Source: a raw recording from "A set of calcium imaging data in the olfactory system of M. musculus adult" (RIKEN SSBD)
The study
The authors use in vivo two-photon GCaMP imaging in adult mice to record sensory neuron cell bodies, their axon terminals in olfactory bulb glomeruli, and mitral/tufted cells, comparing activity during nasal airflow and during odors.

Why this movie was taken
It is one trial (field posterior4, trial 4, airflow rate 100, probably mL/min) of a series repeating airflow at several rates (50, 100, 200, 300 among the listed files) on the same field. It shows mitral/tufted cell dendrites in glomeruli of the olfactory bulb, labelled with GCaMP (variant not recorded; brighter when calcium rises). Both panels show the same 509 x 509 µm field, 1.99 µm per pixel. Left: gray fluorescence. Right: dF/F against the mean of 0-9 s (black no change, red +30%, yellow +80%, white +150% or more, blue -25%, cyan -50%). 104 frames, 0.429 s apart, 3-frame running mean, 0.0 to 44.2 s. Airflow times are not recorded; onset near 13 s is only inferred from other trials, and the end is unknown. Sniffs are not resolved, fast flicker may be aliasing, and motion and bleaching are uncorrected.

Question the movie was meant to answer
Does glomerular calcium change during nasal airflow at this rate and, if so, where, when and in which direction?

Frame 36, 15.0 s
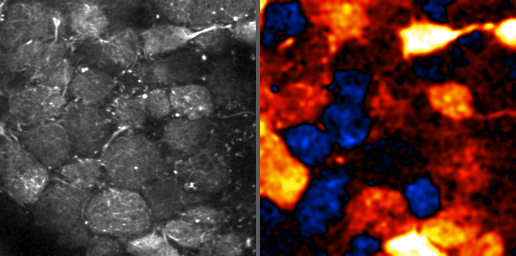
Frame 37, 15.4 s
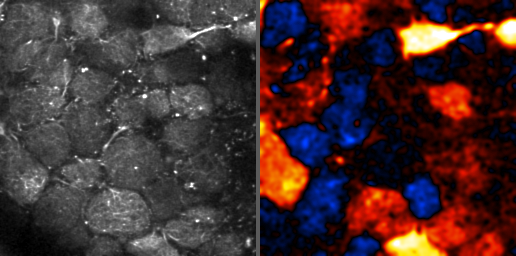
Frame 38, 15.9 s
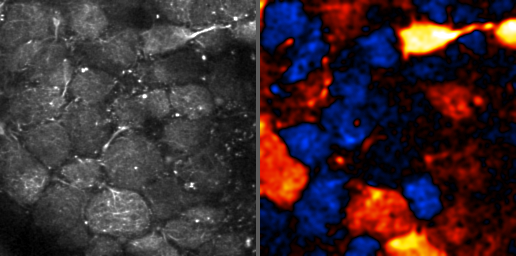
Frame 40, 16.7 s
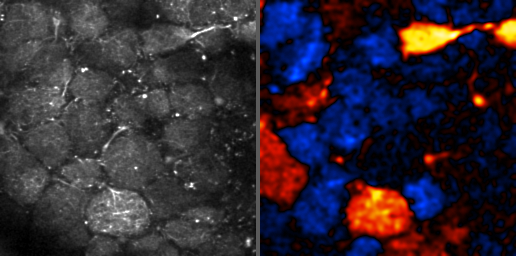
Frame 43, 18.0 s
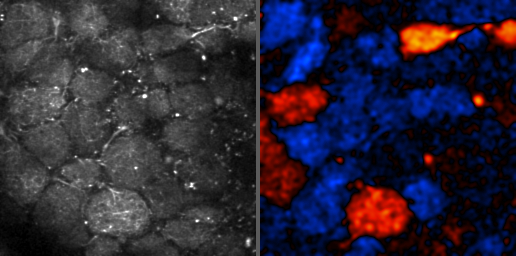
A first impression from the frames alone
The two tufts still active at the end of the trial are both territories that were suppressed during the first response. The late joiner is a clear dip at about 15-24 s. By position, the elongated branching flank tuft that is elevated from about 29 s also matches a strip that was clearly suppressed at about 16-25 s, which the notes did not connect. Both cross baseline after the second wave begins and stay raised (about +25-35% and +15-20%) to 44.2 s. GCaMP decay cannot explain more than 10 s of elevation, so firing must be ongoing. A long sign reversal in the tufts that were suppressed is not explained by a simple end of inhibition. Possible causes are post-inhibitory rebound into a self-sustaining tuft state, recovery of presynaptically inhibited or lost sensory input, or a slow modulatory change. Two glomeruli in one trial could be coincidence, and persistence varies in the other trials.

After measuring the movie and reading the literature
Two airflow-silenced glomeruli brighten after airflow stops
In one imaged patch of mouse olfactory bulb, two glomeruli dimmed during about ten seconds of nasal airflow and then became brighter than at rest in all six trials, staying brighter to the end of the recording in eleven of twelve cases, though most dimmed glomeruli did not do this.

Untested first: there is no zero-flow trial, no airflow timing and no sensory-input imaging, so the cause is open.

The observation holds. The glomerulus beside the large bright one falls to -23% at 16-23 s and stands at +37% at 32-44 s; the oblique flank tuft goes from -30% to +25%, in one and the same outline. One correction: the flank tuft is briefly excited before its dip. Over six movies, at rates 50 to 300, both territories dip and then rise above the field in 12 of 12 cases; 11 of 12 are still raised at 40-44 s. The exception is the flank tuft in 100_3, back at rest by about 40 s. The late glomerulus starts to rise at 24.0-24.9 s in 6 of 6 trials, which I infer to be the end of airflow.

Processing is an unlikely source. The running mean spans 1.3 s, the shared baseline would push dip and late signal the same way, and the signs survive other gamma and offset choices. Lateral drift is at most 0.4 px. Bright puncta shift by up to -8% and +9% in some movies, so some focus change is possible, but it would not reverse single glomeruli between unchanged neighbours. The two regions were outlined with the main movie's own maps, so the other five movies are the fair test.

The interpretation is only partly supported. Of 14 regions suppressed in at least five of six trials, 3 are late-active in at least five; of the other 16, none. Within the 18 regions suppressed on average, deeper dips go with larger late signals, even with dip and late taken from different trials (mean rho -0.66; -0.51 without the two). Across all 30 the link vanishes once baseline restlessness is held constant (+0.08), and trial-to-trial dip depth predicts nothing. So suppression marks candidates; it neither suffices nor sets the size. Tonic drive that airflow removes and that returns enhanced would fit, as would rebound within the bulb. Sustained calcium is seen; sustained firing is inferred.

The kind of event is known. The nearest paper I opened, PMC13066794, shows in the same type of recording that odor OFF patterns invert ON patterns and that odor information persists 10 s or more. What remains is airflow without added odor, in two glomeruli of one field. I found no report of that, but the source paper could not be read and may plot it. Zero-flow trials, varied airflow duration and glutamate imaging of these glomeruli would decide.

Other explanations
1. Inherited sensory input: airflow lowers tonic sensory drive, which returns enhanced. About 35%. For: PMC8059884, MT calcium suppression nearly always matched by reduced glutamate input; PMC13116878, basal activity partly airflow-driven; baseline SD tracks dip (rho -0.71) and late signal (+0.58). Untested: no input imaging.

2. Rebound in the bulb (release from inhibition, bistability, feedback). About 40%. For: the relation within suppressed ROIs; PMC13066794; PMC4254087. Against: 11 of 14 consistently suppressed ROIs lack a consistent late rise; no trial-to-trial grading. Untested: no block of inhibition.

3. Arousal, neuromodulation or respiration change. About 15%. For: field median rises 3-9% late. Against: only 3 of 30 ROIs are consistently raised above it. No breathing trace.

4. Optical artefact or data processing. About 3%. Puncta shift by up to -8% and +9% in some movies and image plane differs between movies, but the two territories reverse sign in 12 of 12, against static neighbours. Axial drift was not measured directly.

5. Coincidence of two glomeruli in one trial. Under 3%: 12 of 12 territory-trials.

6. Slow decay of a brief OFF burst. About 5%. Late joiner slopes at 30-44 s are -0.013 to +0.005 per s; flank in 100_3 decays at -0.040 per s, so there it may be decay. Slow calcium handling is not excluded.

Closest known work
Nearest: PMC13066794 (passages read). MT dendrites in glomeruli of Thy1-GCaMP6f mice, odors. Same: ON and OFF ensembles anticorrelated; its discussion says OFF-responding glomeruli are suppressed during ON; odor information lasts 10-15 s after single presentations and through the interval of about 50 s with repeats. Left as new: the stimulus is airflow without added odor, at four rates, in two glomeruli of one field.

PMC4254087 (passages read): rat mitral cells; odors trigger long bursts; bistability suggested. Differs: erratic, after excitation, odors.

PMC13116878 (passages read): basal glomerular map partly set by airflow; cites airflow responses in about 50% of sensory-axon and 80% of mitral glomeruli. No OFF dynamics in the passages read.

PMC8059884 (passages read): MT suppression nearly always accompanied by glutamate suppression; odors.

PMC4219419 (passages read): mitral cells occasionally show odor OFF responses; none detected in tufted cells.

PMC6397952 (search hit only; not opened): MT cells tuned to concentration decrements.

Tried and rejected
- General rule that suppressed glomeruli become late-active: rejected; 3 of 14, and G3, G13, G15 barely overshoot.
- Field-wide dip-late link independent of baseline activity: not found, partial rho +0.08.
- Graded rebound from trial to trial: not found.
- Dip versus early OFF signal: rho 0.01.
- Pixel correlation with toroidal-shift null: rho -0.07 to -0.25, p below 0.05 in 4 of 6 movies; not 100_2 (0.10) or 50_4 (0.24).
- Per-movie ROI rank correlation: p below 0.05 in 4 of 6; 50_4 (0.11) and 200_2 (0.06) not.
- Rim before centre in the late joiner at 25.5-29 s: rim higher in 6 of 6; may be two territories or plane, not claimed.
- Flank onset later at 200 and 300 (25.7, 27.0 s): one trial each, plane differs, not claimed.
- Processing: the 3-frame mean (1.3 s) cannot create 10-20 s changes; the shared F0 would bias dip and late in the same direction, not opposite; unsubtracted offset shrinks dF/F; signs survive gamma and offset changes.

